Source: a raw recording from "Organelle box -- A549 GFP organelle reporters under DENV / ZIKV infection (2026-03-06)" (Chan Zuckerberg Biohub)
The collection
Live A549 human lung adenocarcinoma cells, each well carrying one GFP-tagged organelle marker, were imaged in 3D every 6 hours on a spinning-disk confocal under four conditions: two uninfected replicate wells, Dengue virus and Zika virus. It lets organelles be compared over time with and without infection.
This movie: one field of uninfected control well B1, one of 18 uninfected fields with this marker; nobody chose it for what it shows. Left panel: GFP-tagged MAP4, a microtubule marker, as a maximum projection that may not span the cells' whole depth. Right panel: label-free phase of the same field, one plane, reconstructed from brightfield. Both are grey. There are only 4 frames, at 0, 6, 12 and 18 h after the first, so cells can move, divide or detach unseen between them. Scale 0.353 µm per pixel. Fluorescence is reduced in size and shown with fixed contrast and gamma 0.7; the brightest parts can saturate. Bleaching, drift and focus are not corrected. No virus was added to this well, and no nuclear or membrane channel is shown.

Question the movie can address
In uninfected cells, how do the MAP4 signal, cell shape and the number and arrangement of cells compare across the four time points?

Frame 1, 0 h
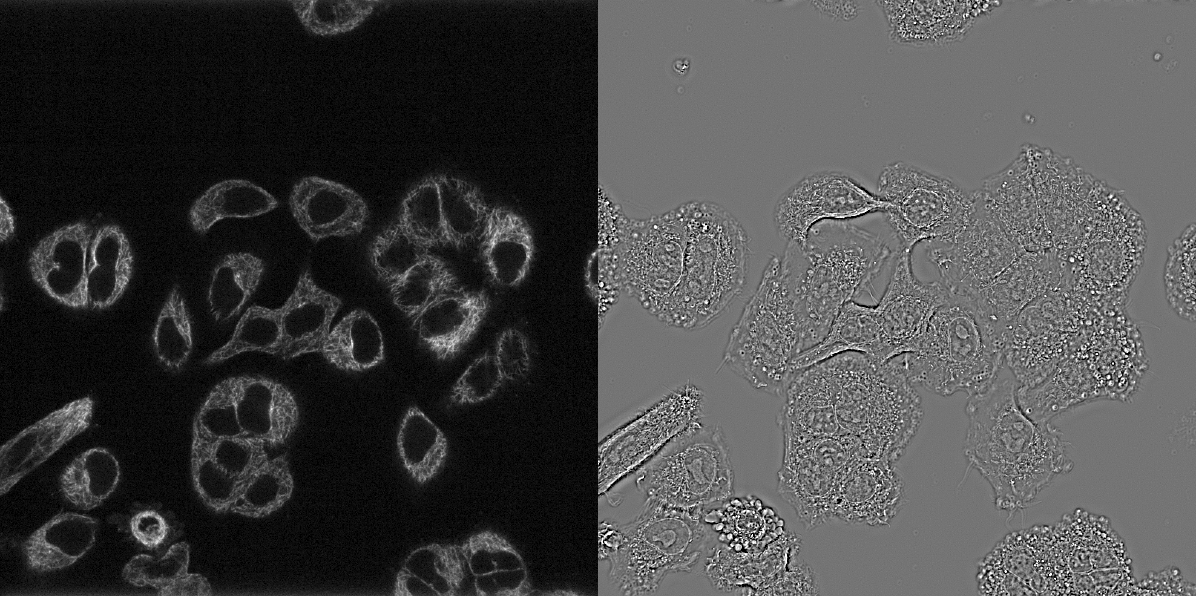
These A549 cells, a lung adenocarcinoma line of epithelial origin, are in interphase almost throughout, with microtubules arranged for transport and shape rather than division. MAP4 binds along the microtubule lattice and, in other work, stabilises it and modulates motor traffic; its GFP tag therefore reports where polymer lies, though brightness also depends on expression and binding. Fine filaments weave through the cytoplasm and skirt the nuclei, which stay dark because MAP4 is excluded from them. Many cells concentrate the network on one side of an off-centre nucleus, probably around the centrosome and Golgi, neither of which is marked.

The cells form cohesive islands covering about half the field, with open substrate between them, so they have room to spread and proliferate. Phase shows thin lamellae reaching well beyond the MAP4 signal; those margins may hold few microtubules, or the projection may miss the basal planes. Closely apposed nuclei could belong to recent daughters or to binucleate cells. I see no convincing spindle. One small rounded cell packs its microtubules into a ring about 13 µm across, around a dark centre that is probably its nucleus, and phase shows it covered in blebs. Blebs accompany cytokinesis and spreading as well as apoptosis [PMC6391022], so one frame cannot say whether it is dividing, respreading or dying.

With no virus added, later frames will show how much growth, movement and microtubule remodelling arises in culture alone, the baseline for judging infection.

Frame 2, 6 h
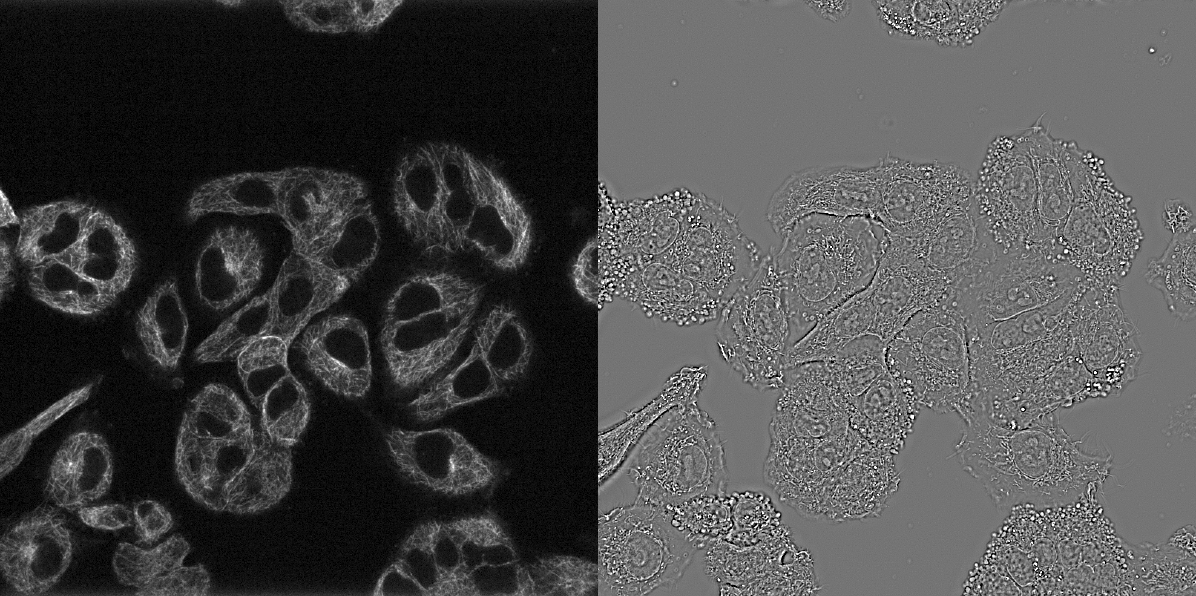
The cells have kept their interphase microtubule networks while reshaping and rearranging. The upper-right island has regrouped into a trio and a pair, though phase still shows cell material between them. The two upper central cells now meet in a continuous MAP4 network with a third nucleus beside them. The island next to them has one nucleus fewer than before, so that third cell probably shifted across rather than being born there; an extra nucleus in the left island could reflect unseen division or a cell moving in. Two small cells with bright peripheral microtubule bundles have appeared above the lower central island, which has itself gone from five nuclei to four; they may be the daughters of the missing cell, but six hours hides their origin and I see no spindle.

The rounded, blebbed cell has given way to two small cells side by side, each with its own nucleus, MAP4 network and blebbed margin. It has probably divided, although a neighbour could have moved in; either way the intact networks argue against its having died.

Several cells now show filaments radiating from a bright spot against the nucleus, which strengthens the case for a centrosomal organising centre, still unmarked. MAP4 filaments also reach farther out in places, through spreading or a different sampled depth. In phase, a lamella of the left island just touches the central island. The elongated left-edge cell has narrowed, probably by retracting.

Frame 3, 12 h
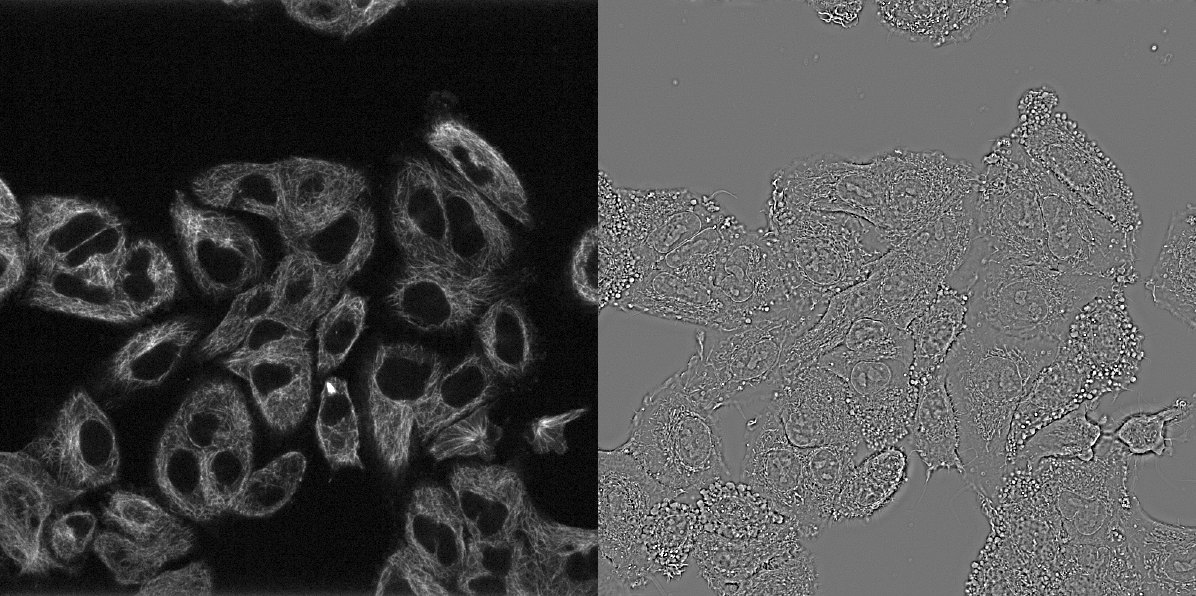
The cells are probably dividing as well as spreading, and this interval gives the best evidence so far. The single cell beside the central island, with its bright juxtanuclear array at 6 h, has given way to two smaller cells in line. An intense MAP4 spot sits in one of them, at the end facing the other, as expected of dense midbody microtubules, though mitosis itself went unseen. At lower right, another single cell is replaced by two compact cells joined by a thin bridge in phase, their MAP4 bundles fanning out; this is probably late cytokinesis or early respreading.

The two small cells above the lower central island have enlarged and filled with finer filaments, supporting recent birth followed by flattening. The two blebbed small cells also persist with filamentous networks. The closely paired right-central nuclei now lie in separate networks, so they were probably neighbouring cells rather than one binucleate cell. The left island has gained a fourth nucleus, of unknown origin. The elongated left-edge cell is no longer recognisable; it may have left the field, detached or flattened. At the edge of the lower central island one cell has drawn into a compact oval with a sharp phase rim and sparse MAP4 filaments, by retraction or perhaps rounding.

In phase, the left and central islands, which barely touched at 6 h, now share a broad border, through spreading or migration, while most cells retain interphase arrays.

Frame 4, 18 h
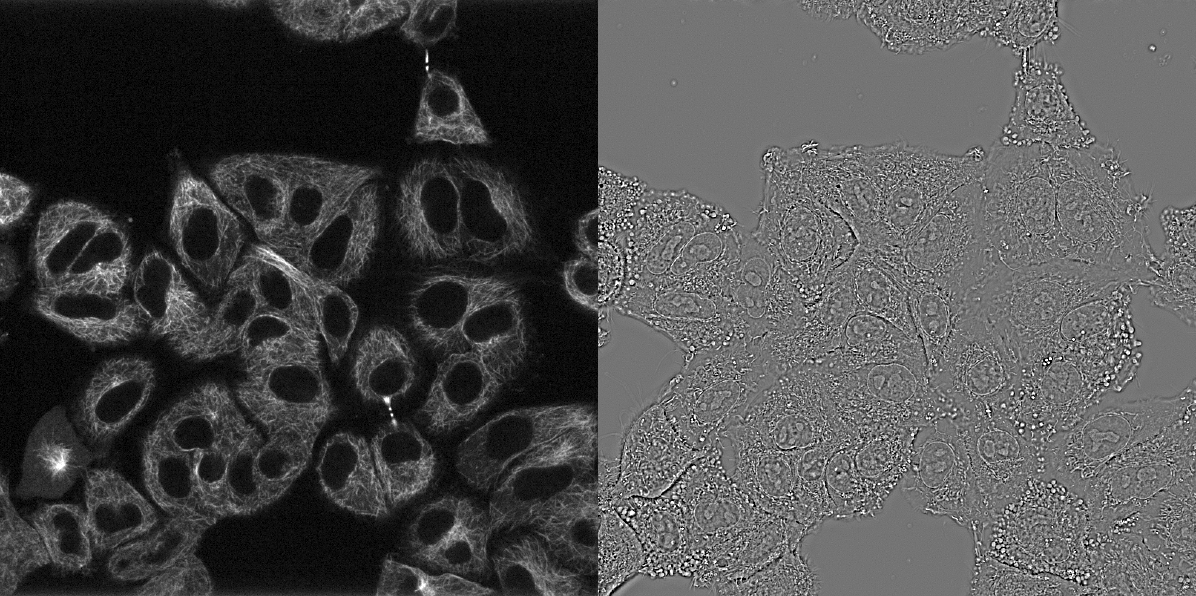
Division is now caught directly. In the lower-left group, where a flat interphase cell lay at 12 h, one cell has no filament network and no nuclear outline in MAP4 or phase. Diffuse MAP4 fills it around a single star-shaped array, as expected when interphase microtubules disassemble, the nuclear envelope breaks down and centrosomes nucleate an aster. In flattened HeLa cells the last interphase microtubules go rapidly as the nuclear envelope becomes permeable [PMC5778756]. It is probably in prometaphase; I cannot tell whether the poles have yet to separate or overlap in projection.

Two other pairs are at the opposite end of division. A beaded MAP4 bridge about 10 µm long links two central cells, and another, matched by a strand in phase, ties a triangular cell to a new cell at the edge of the top group. Both probably await abscission, although their networks have already rebuilt. The upper pair may descend from the elongated cell that bordered the upper-right island at 12 h and is now gone. The central pair more likely derives from the large cell beside the 12 h spot pair, because that cell is missing while two small cells still lie near the spot pair's positions.

The lower central island now holds five nuclei, two closely apposed where the compact oval cell was, so that cell may have divided too. The two blebbed cells have flattened and keep interphase networks. The lower-right daughters have probably spread into broad neighbours. Cells now close more of the central gaps and cover about 70% of the field, so uninfected controls include proliferation, crowding and mitotic MAP4 redistribution.

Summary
These uninfected A549 cells maintain interphase microtubule networks for support and transport, dismantling them only to divide. At 0 h, MAP4 filaments fill the cytoplasm around dark nuclei in separate cohesive islands, and one small cell is rounded and blebbed. By 6 h, neighbours have regrouped, several arrays focus beside the nucleus, probably at centrosomes, and two small blebbed cells stand where the rounded one was, so it had probably divided rather than died. At 12 h, two places that had held single cells contain paired smaller cells, one pair facing across an intense MAP4 spot and the other joined by a thin bridge, so both had probably divided unseen. By 18 h, one cell holds a single aster in diffuse MAP4 with no clear nucleus, probably entering mitosis, while two pairs with rebuilt networks remain linked by bright bridges. Known mitotic remodelling explains this sequence, although no one cell is followed through it. Spreading and migration meanwhile join the islands.

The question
Partly answered. Comparing 0 h with 18 h, MAP4 stays filamentous in nearly all cells, with wider networks in many; the clear departures are the 0 h ring, the 12 h spot and fans and the 18 h aster and bridges. Shape varies: some cells flatten, including the blebbed pair, while others narrow or become angular. An approximate count by eye gives 33, 36, 40 and 41 cells at the four times, and cells cover about 50, 56, 64 and 70% of the field in phase. Islands first touch at 6 h and form almost one sheet by 18 h. Cells crossing the field edge may contribute alongside division, and an elongated cell at the left edge is lost by 12 h. Six-hour gaps leave lineages inferred. Varying depth, focus and bleaching, plus saturation, prevent reading brightness as MAP4 amount. Two other uninfected fields, one from this well, also filled in, but this field alone gives no variability and no infection effect.

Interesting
First, midbody-like bridges persist beside rebuilt interphase networks at 18 h. The 12 h spot and the central 18 h bridge might be one structure, implying abscission delayed beyond six hours, but two separate divisions are likelier: the large cell beside the spot pair has disappeared, and in HeLa cells bridge microtubules are cut on average 90 minutes after furrowing [PMC10908825]. Imaging every 5–10 minutes with an ESCRT-III marker would time abscission.

Second, the 18 h aster sits in a cell that still looks broad and angular, whereas cells with diffuse MAP4 and bright asters or spindles in another field of this well are rounded. It could be early prometaphase before full rounding, overlapping poles, or a monopolar spindle. Mitotic entry is likely; which form is uncertain. DNA and centrosome markers in the full stack, followed over time, would distinguish them.

Third, phase-dense granules or blebs crowd the free margins of many compact cells, while the flatter cells look smoother. They could be blebs, vesicles or lipid droplets, perhaps linked to adhesion or tension. In the blebbed pair they thin out as the cells flatten. The pattern is moderately clear, its identity unknown. Membrane and lipid dyes, then myosin inhibition, would test this.

